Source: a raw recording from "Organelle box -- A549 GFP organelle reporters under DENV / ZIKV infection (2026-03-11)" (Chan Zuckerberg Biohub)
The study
Live A549 human lung adenocarcinoma cells, each well carrying one GFP-tagged organelle marker, were imaged in 3D every 6 h on a spinning-disk confocal: two uninfected wells, one with Dengue virus and one with Zika virus.

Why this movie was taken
It is one of 18 uninfected control fields for this marker (wells A1 and B1; this one is B1), to be compared with 9 Dengue and 9 Zika fields. It was not chosen for what it shows and may be uneventful. Two grey panels show the same field. Left: GFP-tagged MAP1LC3B, a marker for autophagosomes, as a maximum projection that may not span the cells' whole depth (reduced in size, gamma 0.7, fixed contrast; the brightest parts can saturate). Right: label-free phase, one plane. 0.353 µm per pixel. Only 4 frames, at 0, 6, 12 and 18 h after the first frame; no virus was added to this well. Cells can move, divide or detach unseen between frames. There is no nuclear, membrane or infection channel, and no correction for bleaching, drift or focus. Fields of one well may overlap and are not independent replicates.

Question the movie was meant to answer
Without virus, how do the MAP1LC3B signal and its distribution, and the cells' shape, number and coverage, compare across the four time points?

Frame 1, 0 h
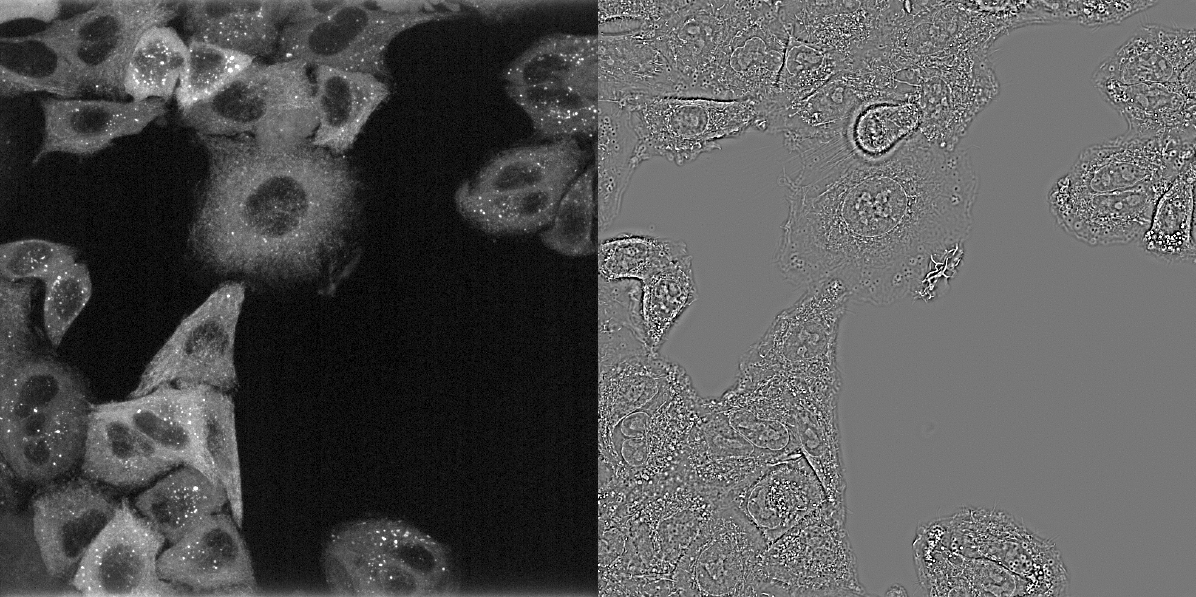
These A549 lung epithelial cells are running low-level, basal autophagy, and the amount differs from cell to cell. LC3B normally exists as a soluble pool; during autophagy, its processed form is joined to phosphatidylethanolamine on growing autophagosome membranes, which engulf cytoplasm and then fuse with lysosomes. Diffuse GFP-LC3B therefore mostly reports the soluble protein, while bright dots are probably autophagosomes, although protein aggregates can look similar. GFP dims in acidic lysosomes, so dot number reflects the balance of formation and clearance and cannot by itself give flux.

Here most cells hold a diffuse cytoplasmic pool around darker nuclei, with anything from a few dots to dozens. Two neighbours in the upper island are bright overall and rich in puncta, whereas the large, very spread cell below that island has mainly diffuse LC3B and small, sparse dots. This variation could come from differing reporter expression, nutrient state or cell-cycle stage.

The cells form cohesive islands beside open substrate, leaving room to spread, migrate and divide. One rounded, refractile cell on the upper island may be entering mitosis or detaching; phase alone cannot decide. With no virus added, the next 18 h will show how much LC3B and coverage vary without infection, the baseline for Dengue and Zika.

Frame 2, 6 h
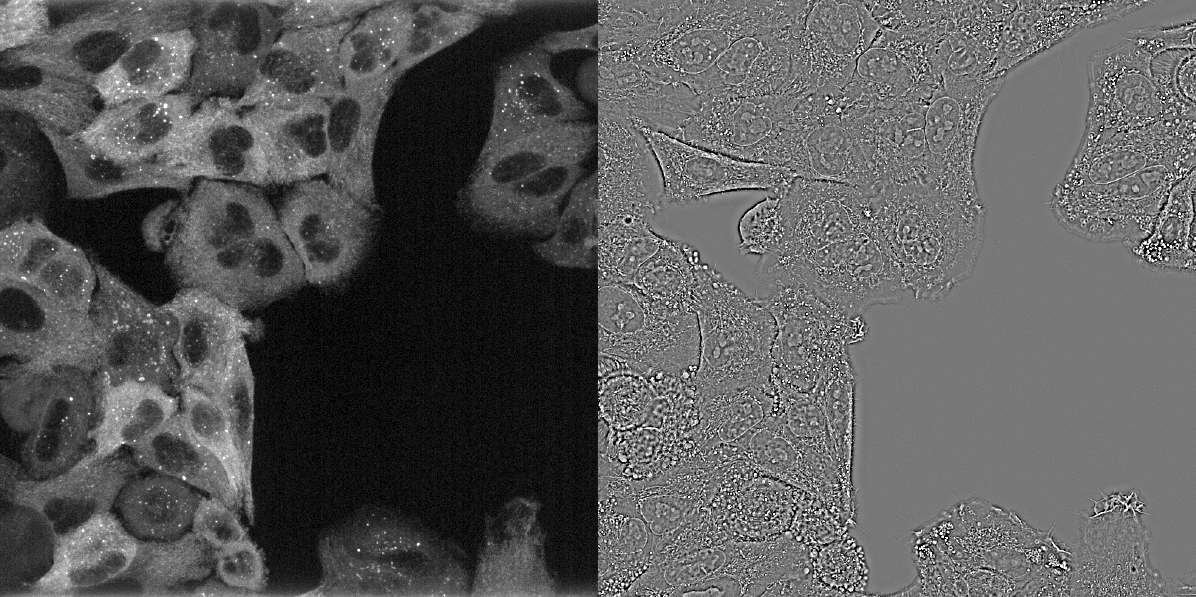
Over these 6 h the uninfected cells spread and probably divided, while autophagy stayed at a patchy basal level. Coverage rose from about 56% to 68% of the field, and nearly half of the gain lies in the gap between the left-hand islands: the lower island, whose tip already reached the very spread cell's thin margin, now meets the cells above it along a broad contact. Most of the open substrate stayed free, but a new protrusion with a ruffled, actin-type front has entered it from the lower edge, its nucleus still out of view.

Two cells now occupy the place of the single, very spread cell, both with the same diffuse, dot-poor LC3B. They are probably its daughters, though immigration is possible. One appears to hold two closely apposed, lobed nuclei in phase, and its neighbour a bilobed one. Three nuclear masses in two cells, if all came from one nucleus, would fit a multipolar division or failed cytokinesis; aneuploid cancer lines such as A549 can do this without virus.

LC3B dots persist in many cells, with no field-wide rise. The cell at the lower edge has fewer bright dots, through clearance or a focus change. The refractile cell is gone from its site, its fate unseen. A small lobe beside the multinucleate-looking cell holds vacuoles but no nuclear shadow, so it is more likely a ruffle or fragment than that cell. Two compact, granule-rich cells at the lower island's corner could be recent daughters or stressed cells.

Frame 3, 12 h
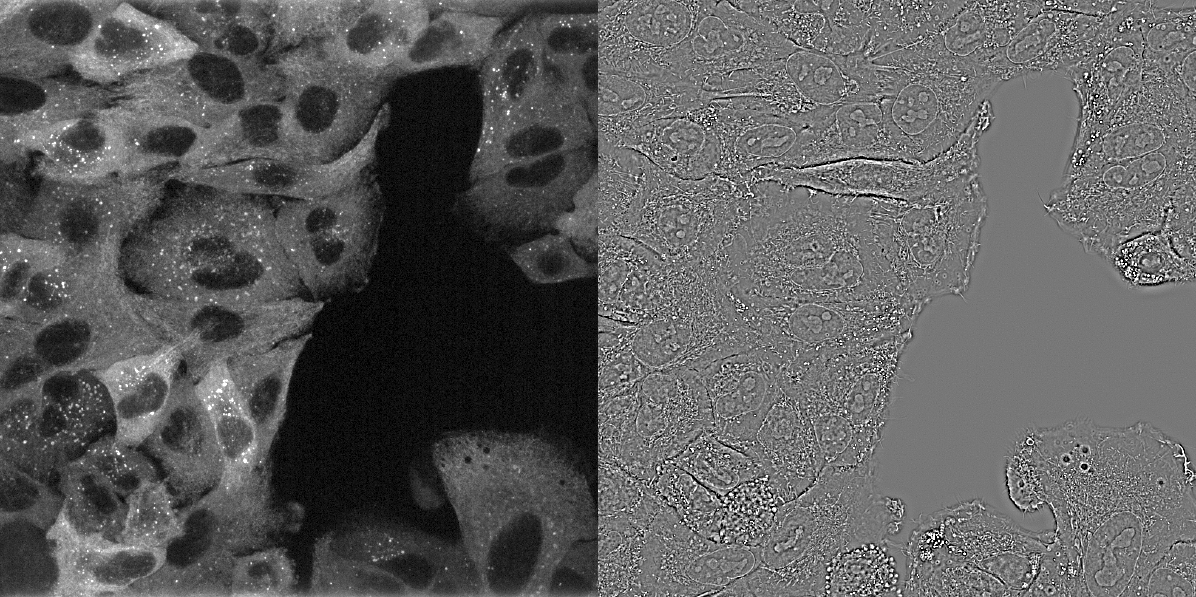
The uninfected cells have closed ranks by spreading and migrating into free space, and now cover about 79% of the field. The gap between the left-hand islands is filled, cells join the upper and right-hand groups at their far end, and the cell that was entering at the lower edge has pushed a broad, fan-shaped front some 25 µm further onto open substrate, bringing its nucleus into view. Crowding, division and loss of contact inhibition at free edges could all contribute; no division was caught. Rounded, LC3B-poor vacuoles just behind the advancing margin could be macropinosomes, which form when ruffles close (PMC4179697), or lipid droplets.

LC3B dots remain patchy, but some cells have changed strongly. The multinucleate-looking cell, dot-poor at 6 h, is probably the same cell now carrying many LC3B puncta around its nuclei, with bright dots up from about 3 to about 45. Several lower-island cells are also richer in dots, while many neighbours stay sparse and the field as a whole has hardly changed per covered area. Autophagosomes in the punctate cell may be forming faster or clearing more slowly; flattening or focus could also reveal more dots, although its diffuse LC3B is no brighter. Its nuclear shadow is curved and lobed, but phase still shows a boundary between two closely apposed nuclei, so it is probably binucleate. Controls evidently vary substantially from cell to cell without virus.

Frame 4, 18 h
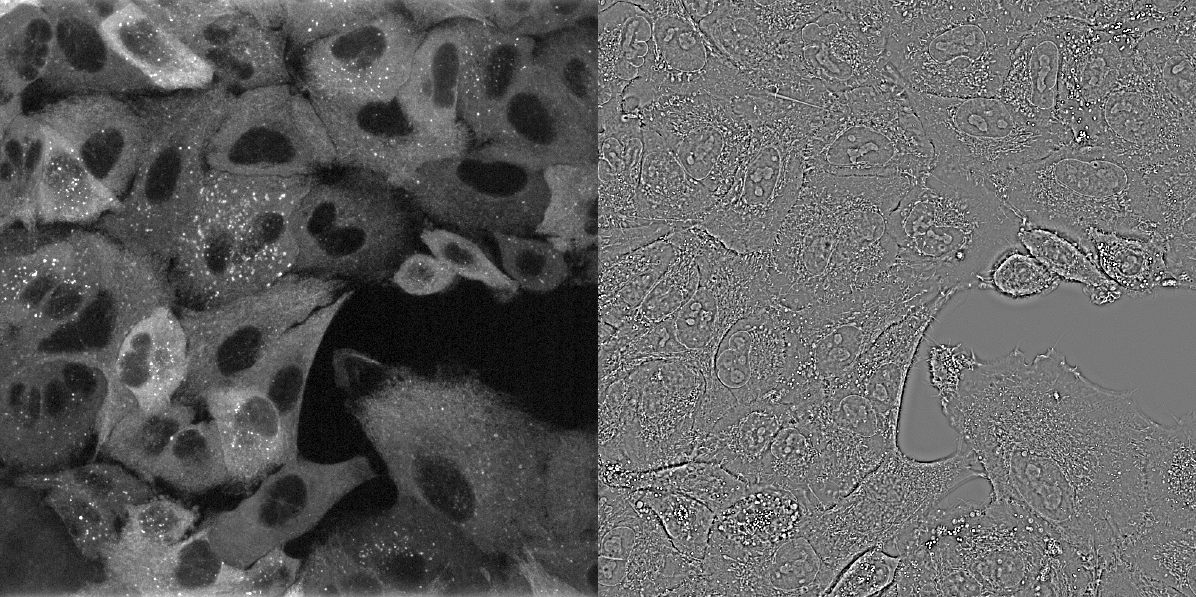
The uninfected sheet is sealing its remaining gap by migration and spreading, and now covers about 91% of the field. The upper island and right-hand group, joined only at their far end at 12 h, now meet along most of their facing edges. The broad lower-edge cell has advanced its ruffled front another 20–30 µm, and its nucleus has moved about 30 µm, so the whole cell is migrating rather than only flattening. A smooth, dot-poor cell of the lower island reaches it with a process, linking these two groups around a small pocket of bare substrate. Above that bridge, the island's smooth, concave free edge suggests actomyosin tension between adhesions; in other epithelia, convex edges crawl and concave ones close like a purse string (PMC12527913). Two small, compact cells now sit next to the right-hand group; they could be recent daughters or migrants, since no division was caught.

LC3B-dot content has diverged further between neighbours, though flux was not measured. The probable binucleate cell has larger, brighter LC3B puncta across its cytoplasm, its bright dots up from about 45 to nearly 80, whereas its bilobed neighbour has lost most of the cluster beside its nucleus. That neighbour's diffuse LC3B has also dimmed by about a third as it spread, so thinning or focus may hide some dots. Because the two share medium, falling nutrients alone cannot explain the difference; cell-intrinsic stress or slower lysosomal clearance may. Most cells remain dot-poor, so increasing coverage has not brought a field-wide LC3B response.

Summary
These uninfected A549 cells closed most of an open substrate while keeping LC3B-dot levels uneven from cell to cell. Soluble GFP-LC3B fills the cytoplasm; autophagy anchors some of it to membranes that enclose cargo and fuse with lysosomes, so dots probably mark autophagosomes. At 0 h the cells formed islands that barely touched, some cells dot-rich and others nearly diffuse. By 6 h the left-hand islands met along a broad contact, two cells occupied the place of one very spread cell, and a ruffled protrusion had entered at the lower edge. By 12 h the left-hand gap had filled, the upper and right-hand groups had joined at one end, and the cell entering at the lower edge had extended a broad front. By 18 h those groups met along most of their edges, the lower-edge cell had migrated further, and a lower-island cell had bridged to it. One probably binucleate cell, likely the same throughout, went from dot-poor at 6 h to strongly punctate at 12–18 h. Dot number diverged between neighbours, but flux was not measured.

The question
The movie answers this partly. Coverage rose clearly, from about 56% of the field at 0 h to 68, 79 and 91% at 6, 12 and 18 h; visible cells, including those cut by the border, rose by eye from roughly 30 to about 45, though division and immigration cannot be separated. Islands became a nearly continuous sheet with broad spread cells at free edges. LC3B stayed mostly diffuse with patchy dots throughout. Individual cells gained or lost many dots, but bright dots per covered area did not rise: about 16, 13, 14 and 11 per 1000 µm². The left-hand side peaked modestly at 12 h and fell back by 18 h. Three other uninfected fields, one from the same well and two from the second control well, also gained coverage, from 43–51% to 69–72%, with dot density falling in two and rising slightly in one. Typical diffuse brightness here changed little, which argues against severe bleaching, but focus, limited projection depth and changing cells prevent reliable intensity comparison. One field cannot define the control range.

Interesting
1. Several cells have lobed or multiple nuclear shadows, including one with two apposed nuclei in phase whose bright dots rose from about 3 at 6 h to 45 at 12 h and nearly 80 at 18 h. Segregation errors or failed cytokinesis could cause stress that raises autophagosome number or slows lysosomal clearance; human trisomic cells, for example, upregulate autophagy through cGAS-STING and TFEB (PMC8253785). The nuclear shapes are moderately certain; the link is weak, since a bilobed neighbour had only a small cluster of dots at 12 h and lost most of it. Test with a DNA label, frequent imaging and bafilomycin A1.

2. The advancing lower-edge cell had mostly diffuse LC3B at 12 and 18 h, with rounded, LC3B-poor vacuoles near its ruffled front at 12 h that were no longer evident at 18 h. These could be macropinosomes, which form when ruffles close (PMC4179697), or lipid droplets. Their presence is fairly certain, their identity unknown. Test with fluorescent dextran and a neutral-lipid dye.

3. A few lower-island cells, clearly from 6 h onward, were packed with refractile granules in phase; some of them were dot-rich and others dot-poor, so granules and LC3B dots do not track each other. Lipid droplets, lamellar bodies (A549 cells have type II alveolar features) or early death could explain this; confidence is low. Test with lipid dye, ABCA3 or LAMP1 labelling, and a caspase reporter.

